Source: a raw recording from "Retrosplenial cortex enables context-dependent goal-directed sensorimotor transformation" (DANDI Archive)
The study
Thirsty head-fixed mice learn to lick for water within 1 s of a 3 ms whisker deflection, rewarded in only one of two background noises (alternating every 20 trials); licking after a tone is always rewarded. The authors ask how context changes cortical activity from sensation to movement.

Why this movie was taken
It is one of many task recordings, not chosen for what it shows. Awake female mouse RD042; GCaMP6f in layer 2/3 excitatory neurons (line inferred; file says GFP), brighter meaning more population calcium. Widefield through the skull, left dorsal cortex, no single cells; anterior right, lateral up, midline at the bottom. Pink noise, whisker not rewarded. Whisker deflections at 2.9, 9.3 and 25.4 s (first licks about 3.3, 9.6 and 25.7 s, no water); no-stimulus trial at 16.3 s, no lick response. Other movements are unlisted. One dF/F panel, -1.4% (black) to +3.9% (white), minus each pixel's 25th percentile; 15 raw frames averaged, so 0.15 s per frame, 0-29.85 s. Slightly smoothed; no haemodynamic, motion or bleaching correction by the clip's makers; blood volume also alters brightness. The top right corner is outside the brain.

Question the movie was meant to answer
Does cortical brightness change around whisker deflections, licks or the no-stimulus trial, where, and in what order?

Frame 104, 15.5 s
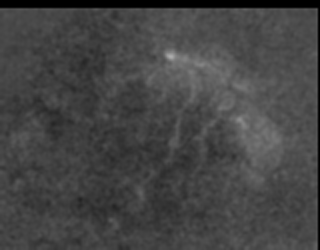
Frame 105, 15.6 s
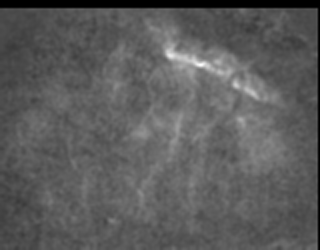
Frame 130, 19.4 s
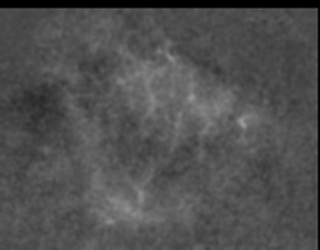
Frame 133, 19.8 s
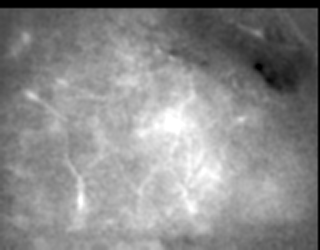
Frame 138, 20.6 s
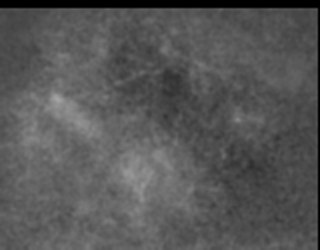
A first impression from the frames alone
The unlisted event at 19.8 s has the lick fingerprint, with sensorimotor foci leading it by about 0.3 s. Seen: 19.8 s shares with 9.6 and 25.6 s the medial and posterior vessel streaks, hard dark spots at the far anterolateral edge and a small sharp spot at the posterolateral corner. 1.1 s shows a weaker version. Before 19.8 s the two foci brighten at 19.5 s, when these motion signs are absent. Inference: the mouse may have licked or made a similar jaw and body movement spontaneously, because the background lists only first licks in trials. If so, the early foci could be self-initiated preparation, unlike the barrel-first order after a deflection. They could also be feedback from a small earlier facial movement.

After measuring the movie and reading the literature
Lick-like movement follows brief focal cortical brightening
With no stimulus logged, the whole brain image shifted as it does when this mouse licks, and two patches of cortex brightened about 0.15 seconds before the shift was visible, but this happened before only 3 of 10 such unlisted shifts and, without the lick sensor or face video, we cannot say whether brain or body moved first.

What cannot be tested comes first: lick-sensor trace, face video, raw 100 Hz frames and haemodynamic correction were not available, so neither licking nor brain-before-body order is established.

What is seen is one clear event. At 19.8 s, with no stimulus listed, the mouse's brain image shifted much as when she licks. Two true lick trials resemble each other in fine vessel-and-edge pattern at 0.52-0.59; the unlisted event resembles either at 0.52-0.54, with ordinary frames near zero. GFP mice, whose fluorescence does not report calcium, show comparable displacement at licks, so this marks movement and blood. It also makes much of the simultaneous field-wide brightening suspect. The marker is not spout contact: in one GFP mouse it begins before the logged lick, and a weak version here falls where the task should have forbidden licks.

At 19.5 s two compact patches, one lateral and one central, brightened more than the rest of the field, the largest excursion of the clip at those places. They lead the first displacement sign by one 0.15 s frame and full displacement by two. Because frames are 0.15 s averages, the real lead could be anywhere from near zero to 0.3 s, and a rise is already visible at 19.35 s.

A rule-based recount weakens the preparation reading. In this mouse both patches rise before 3 of 10 unlisted lick-like onsets (2 of 3 in this clip, 1 of 7 in the other session) and before 0 of 5 whisker-evoked licks. In another calcium mouse, RD055, joint rises occurred four times without the movement pattern. Across two GFP mice 0 of 11 onsets met the criterion and the biggest joint rises were about half as large, which favours calcium for the 19.5 s patches; but one GFP mouse brightens diffusely in the centre before lick motion, so blood or motion is not wholly excluded.

The likeliest cause is a spontaneous orofacial or body movement, with sensory and motor cortex active around a start too small to shift the image. Anterolateral motor cortex shows no early excess, and the patches lie on the somatosensory side, which suits concurrent activity or feedback at least as well as preparation.

I found no spontaneous-lick map in the passages read of the source paper. The nearest result opened, PMC9671502, already shows widefield activity preceding self-initiated actions, licks included. What remains is a single clear example, interesting as a cue to align many spontaneous licks to jaw video, and no more.

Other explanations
1. Self-initiated lick preparation (0.2). For: foci precede visible displacement; indicator lag would place neural activity earlier still. Against: paired foci at only 3 of 10 unlisted onsets; no anterolateral motor excess (-0.08 one frame before onset); joint rises occur without the fingerprint in RD055 (4).
2. Sensory feedback from, or activity concurrent with, a smaller whisker, jaw or paw movement (0.65). For: lateral/central somatosensory position, rise already at 19.35 s in tongue-jaw S1, variability between events, and other movements with different vessel patterns (2.55-3.0 and 15.6 s). Against: no displacement detected at 19.5 s; no video.
3. Motion or blood artefact. Likely for much of the 19.8 s field-wide brightening, because GFP mice brighten by roughly 0.2-1.5% with lick motion. Less likely for the foci (GFP 0 of 11, half amplitude), but the PB201 diffuse pre-motion brightening means it is not excluded.
4. Unrelated spontaneous cortical event. The pairing with later movement in both main-movie joint-rise events (2 of 2) argues mildly against; four RD055 rises without movement signature argue for. With rival 3 about 0.15.
5. Unlisted stimulus: unlikely; no trial listed near 19.3 s.
6. Lick-specificity failure: the weak 1.05 s fingerprint falls 1.85 s before a stimulus although at least 2 s without licks is required; borderline because of rounding.

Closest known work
Nearest: PMC9671502 Mitelut 2022 (opened passages): widefield calcium in mice predicts self-initiated lever pulls, and paw movements and licks, seconds ahead. Same: self-initiated movement preceded by dorsal-cortex change. Differs: many averaged or decoded events with video. Left as new: only one clear single-trial example of two somatosensory-side foci, unproven as preparation.
PMC10255067 (opened): ALM neurons carry information 0.2-0.33 s before the sensor for spontaneous licks; first mouth movement ~62 ms before it. Similar time scale; electrophysiology, different area.
PMC6859494 Mayrhofer 2019 (opened): tjM1 and wS1 cell responses to spontaneous licks and small preparatory jaw movements; two-photon.
PMC8285666 Esmaeili 2021 (opened): widespread delay activity largely tracks anticipatory movement; cued.
PMC7332290 (opened): home-cage widefield imaging; the abstract mentions spontaneous and movement-triggered signals; no matching map in passages read.
PMC12119086 (abstract only): haemodynamic contamination measured with GFP.

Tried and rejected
Against my reading: paired foci absent at 7 of 10 unlisted onsets and 5 of 5 evoked licks; four joint rises in RD055 without fingerprint; GFP joint rises at half amplitude, and a diffuse central pre-motion brightening in PB201; foci places selected from the tested event; 1.05 s event inside the required no-lick window; rise already at 19.35 s; template transfer between sessions only 0.53; the 0.6% criterion and the onset rule were set after seeing the data. My first count for the second session (about 1 of 5) used hand-chosen events; the rule-based count is 1 of 7, and the rule itself misses the 19.95 and 25.5 s peaks found in a check. 25.5 s lacked foci when tabulated; 19.95 s was not tabulated.
Rejected: brightness alone as cause of the template match; fingerprint as proof of a registered lick; stereotyped prelude to all lick-like events; the 9.1 s inter-trial gap as evidence of a lick, since 6-10 s is normal.
Averaging/projection: each frame averages 15 raw frames (0.15 s), so foci and first motion could be near-simultaneous or reordered within adjacent bins. Subtraction of each pixel's 25th percentile cannot create the frame-to-frame rise. The 30 s excerpt limits the count. Only dF/F frames are supplied, so no direct registration was attempted.

